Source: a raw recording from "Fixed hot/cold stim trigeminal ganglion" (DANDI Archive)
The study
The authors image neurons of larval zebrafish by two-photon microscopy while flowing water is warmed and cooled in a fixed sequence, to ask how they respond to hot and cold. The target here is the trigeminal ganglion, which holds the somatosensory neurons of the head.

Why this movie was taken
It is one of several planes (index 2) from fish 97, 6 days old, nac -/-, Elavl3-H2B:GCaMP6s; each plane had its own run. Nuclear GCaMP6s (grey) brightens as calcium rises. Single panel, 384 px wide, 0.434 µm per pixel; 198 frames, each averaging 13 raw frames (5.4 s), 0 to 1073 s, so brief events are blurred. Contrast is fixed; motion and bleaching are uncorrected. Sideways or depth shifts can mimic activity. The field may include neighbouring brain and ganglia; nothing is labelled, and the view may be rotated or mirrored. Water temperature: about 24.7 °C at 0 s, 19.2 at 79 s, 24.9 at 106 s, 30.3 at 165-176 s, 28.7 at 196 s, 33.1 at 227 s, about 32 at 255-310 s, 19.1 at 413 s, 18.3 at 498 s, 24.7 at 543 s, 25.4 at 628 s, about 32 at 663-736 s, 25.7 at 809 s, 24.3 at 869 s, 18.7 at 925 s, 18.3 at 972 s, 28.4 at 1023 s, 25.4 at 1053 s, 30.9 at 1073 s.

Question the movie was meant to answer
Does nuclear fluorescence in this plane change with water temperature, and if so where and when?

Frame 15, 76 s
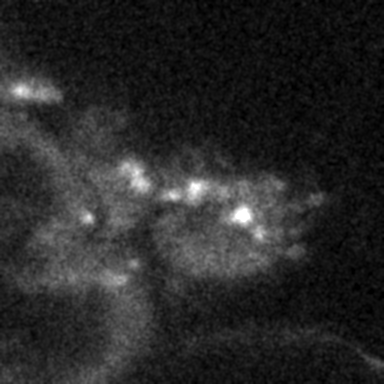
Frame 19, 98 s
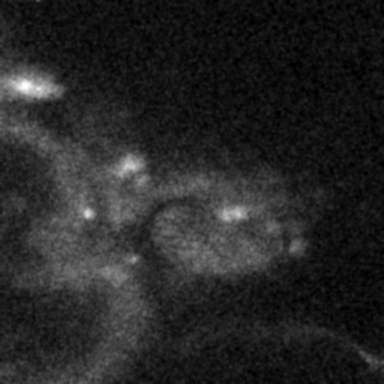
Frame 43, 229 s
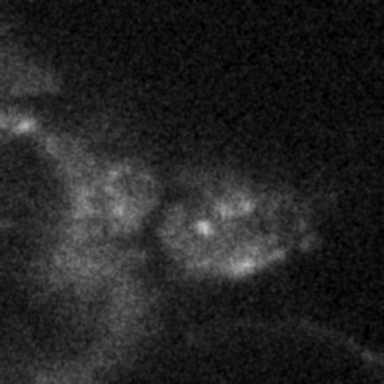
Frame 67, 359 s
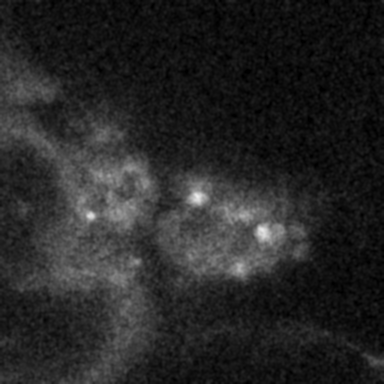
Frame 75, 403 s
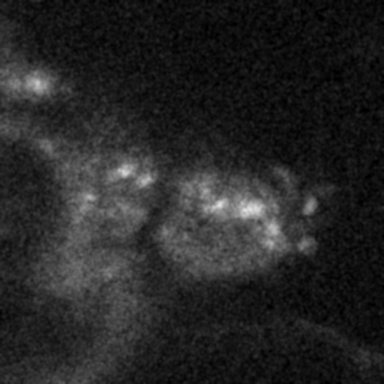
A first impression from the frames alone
An edge site lights after a similar drop in temperature, not at a fixed temperature. Seen: nuclei at nearly the same place on this edge brighten during all four coolings and fade each time, in the second and fourth while water stays cold or keeps falling. Inference: linear interpolation between the listed temperatures puts onset near 20.5 °C in the first and fourth coolings but near 26-27 °C in the second and third. These onsets share a fall of roughly 4-6 °C from the preceding plateau. A fixed cold threshold would not give this. The site could report temperature relative to an adapting baseline, a stronger reading than 'responds to falling temperature'. Depth shift is uncontrolled, and I cannot show that it is one cell, but my notes record the site repeating in a run at another depth.

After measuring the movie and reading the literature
Cold-responding spot has no single temperature threshold
In a larval fish's head, probably in the trigeminal ganglion, one nucleus-sized spot lit up at about 28-29 °C when water cooled from 32 °C but only at about 20-21 °C when cooling began near 24-25 °C, so recent temperature history, and not one fixed cold threshold, sets when it responds.

Two things speak against the finding as first written. The site is one nucleus-sized spot in three of four coolings: the first cooling lights a different spot 4 µm away. And adaptation itself is not demonstrated: simple models of it do not predict a held-out cooling, and the tests that would separate drop from rate need other ramps.

What is seen is history dependence. The spot, on the edge of an oval cluster that is probably trigeminal ganglion, turns on at about 28-29 °C in the two coolings from 32 °C and at 20-21 °C in the cooling from 24-25 °C. It is dark throughout a hold near 25 °C reached by warming from 18 °C, and bright at that temperature when falling from 32 °C. Focus drift is real here, up to 4.5 pixels sideways with depth changes, so I matched frames by the appearance of quiet tissue. All 15 bright frames have a hold frame that looks as similar as hold frames do to each other, and the spot is dark in every one. One fixed cold threshold cannot give that. Drift probably does shorten the response in the second cooling, since a similar spot in plane 0 stays on a minute longer. Plane 0 shows the same onset order, but its depth match is poor and its time course differs, so it is support and not a controlled replicate.

Is this peculiar to one site? No. Choosing spots only by their response to coolings from 24-25 °C, 106 of 191 in six movies from three fish were more active at 24-27 °C when falling from 32 °C than in the hold; 12 were reversed and 73 showed neither. In the oval of fish 97 it was 35 of 57, with one reversed. An earlier test, 62 of 100 with 2 reversed, was helped by selection. Some cells are counted in more than one plane and many lie outside the oval.

Could processing make it? Each frame averages 5.4 s, which blurs onset by about 0.5-0.8 °C at these ramps; slow nuclear indicator and skin lag add perhaps 1-2 °C (inference), far below 7-8 °C. Fixed display contrast was inverted and clipping is at most 0.4 % of pixels. The single plane is the real limitation, because depth can only be matched indirectly.

This behaviour is expected of vertebrate cold receptors: mouse corneal cold endings adapt through TRPM8 desensitisation (PMC4591370), and mouse cold withdrawal follows the difference from ambient (reviewed in PMC7153793). Cause is untested here. What remains new is the setting, a fish larva imaged at nuclear resolution. I call it a new case of a known kind.

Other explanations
1) One fixed cold threshold: excluded for A (under 3 %), seen directly at matched temperature and appearance [26, 35]; not excluded for other cells (73 of 191 show no difference, 12 the reverse [35]).
2) Depth drift: drift is real [9, 14]. It may shape the fades, especially C2. As the cause of A's onset difference about 7 %, because matched-appearance frames still differ [35]; the axial spacing is unknown and matching is indirect.
3) Different nuclei: C1 yes (about 85 %, [17]). For C2-C4, one nucleus likely (75-80 %), but plane 0 shows adjacent stacked spots [18, 23] and its time course differs from A [26], so two nuclei are not excluded.
4) Smoothed cooling-rate detector instead of adapting baseline: about 35 %; not separable, both fit alike and neither cross-validates [22]. An instantaneous rate detector is unlikely, since C4 onset comes 35-40 s into a steady -0.1 °C/s ramp [26].
5) Indicator or water-to-skin lag: same sign in all coolings, about 1-2 °C at these rates (inference); too small for 7-8 °C.
6) Network or movement-linked input, or non-ganglion cells: untested; anatomy is inferred from position.

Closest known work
NEAREST OPENED: PMC4591370 (opened, passages): mouse corneal cold endings fire on cooling, adapt to the new temperature and fall silent on warming; TRPM8-desensitisation model with hysteresis. Same: response depends on adaptation state. Differs: mammal, nerve endings and model, start near 33 °C.
PMC7153793 (opened, passages): review reporting Brenner 2014, that mouse paw withdrawal follows the difference from ambient surface temperature, reduced without TRPM8 or with a PLC inhibitor. Same principle, at behavioural level in mice.
PMC4197096 (Brenner 2014): tried, not available [33]. PMC6618937 (Fujita 2013, ambient temperature shifts TRPM8 threshold): tried, not available [27]; title seen in a reference list [24].
PMC7468449 and PMC11273221 (opened, passages): reviews of mammalian cold transduction; no zebrafish trigeminal result in the passages seen.
LEFT AS NEW: only that start-temperature-dependent cooling onset is visible by calcium imaging in an ectotherm larva, probably in trigeminal neurons.

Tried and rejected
Four coolings as one nucleus: rejected for C1 [17]. Depth drift as the whole explanation: rejected for A's onset by two depth controls [26, 35], retained for the C2 fade. Plane 0 as a depth-controlled replicate: rejected, poor match [35]. Model fitting as proof: rejected, cross-validation fails [22]. The 28.4→25.4 °C cooling (1023-1053 s): A 0.07 [23], 8 of 122 ROIs cross threshold [19]; the 3 °C drop is just below A's onset drop, so compatible but not decisive. Paired-onset test (83 of 100 ROIs >3 °C higher from warm start [26]): biased, since coolings from 24-25 °C cannot show a warmer onset, and 8 of those 100 had warm-start onsets below 22 °C. First matched-temperature test (62 of 100, 2 reversed [30]): ROIs had been selected partly on the outcome, so replaced by the neutral-selected test (106 of 191, 12 reversed [35]), which is weaker. In fish 80 that test gives 20 of 36 with 7 reversed [35]. Field-wide ROIs may include brain and other ganglia; sister planes can count a cell twice; the tests on them are therefore descriptive.

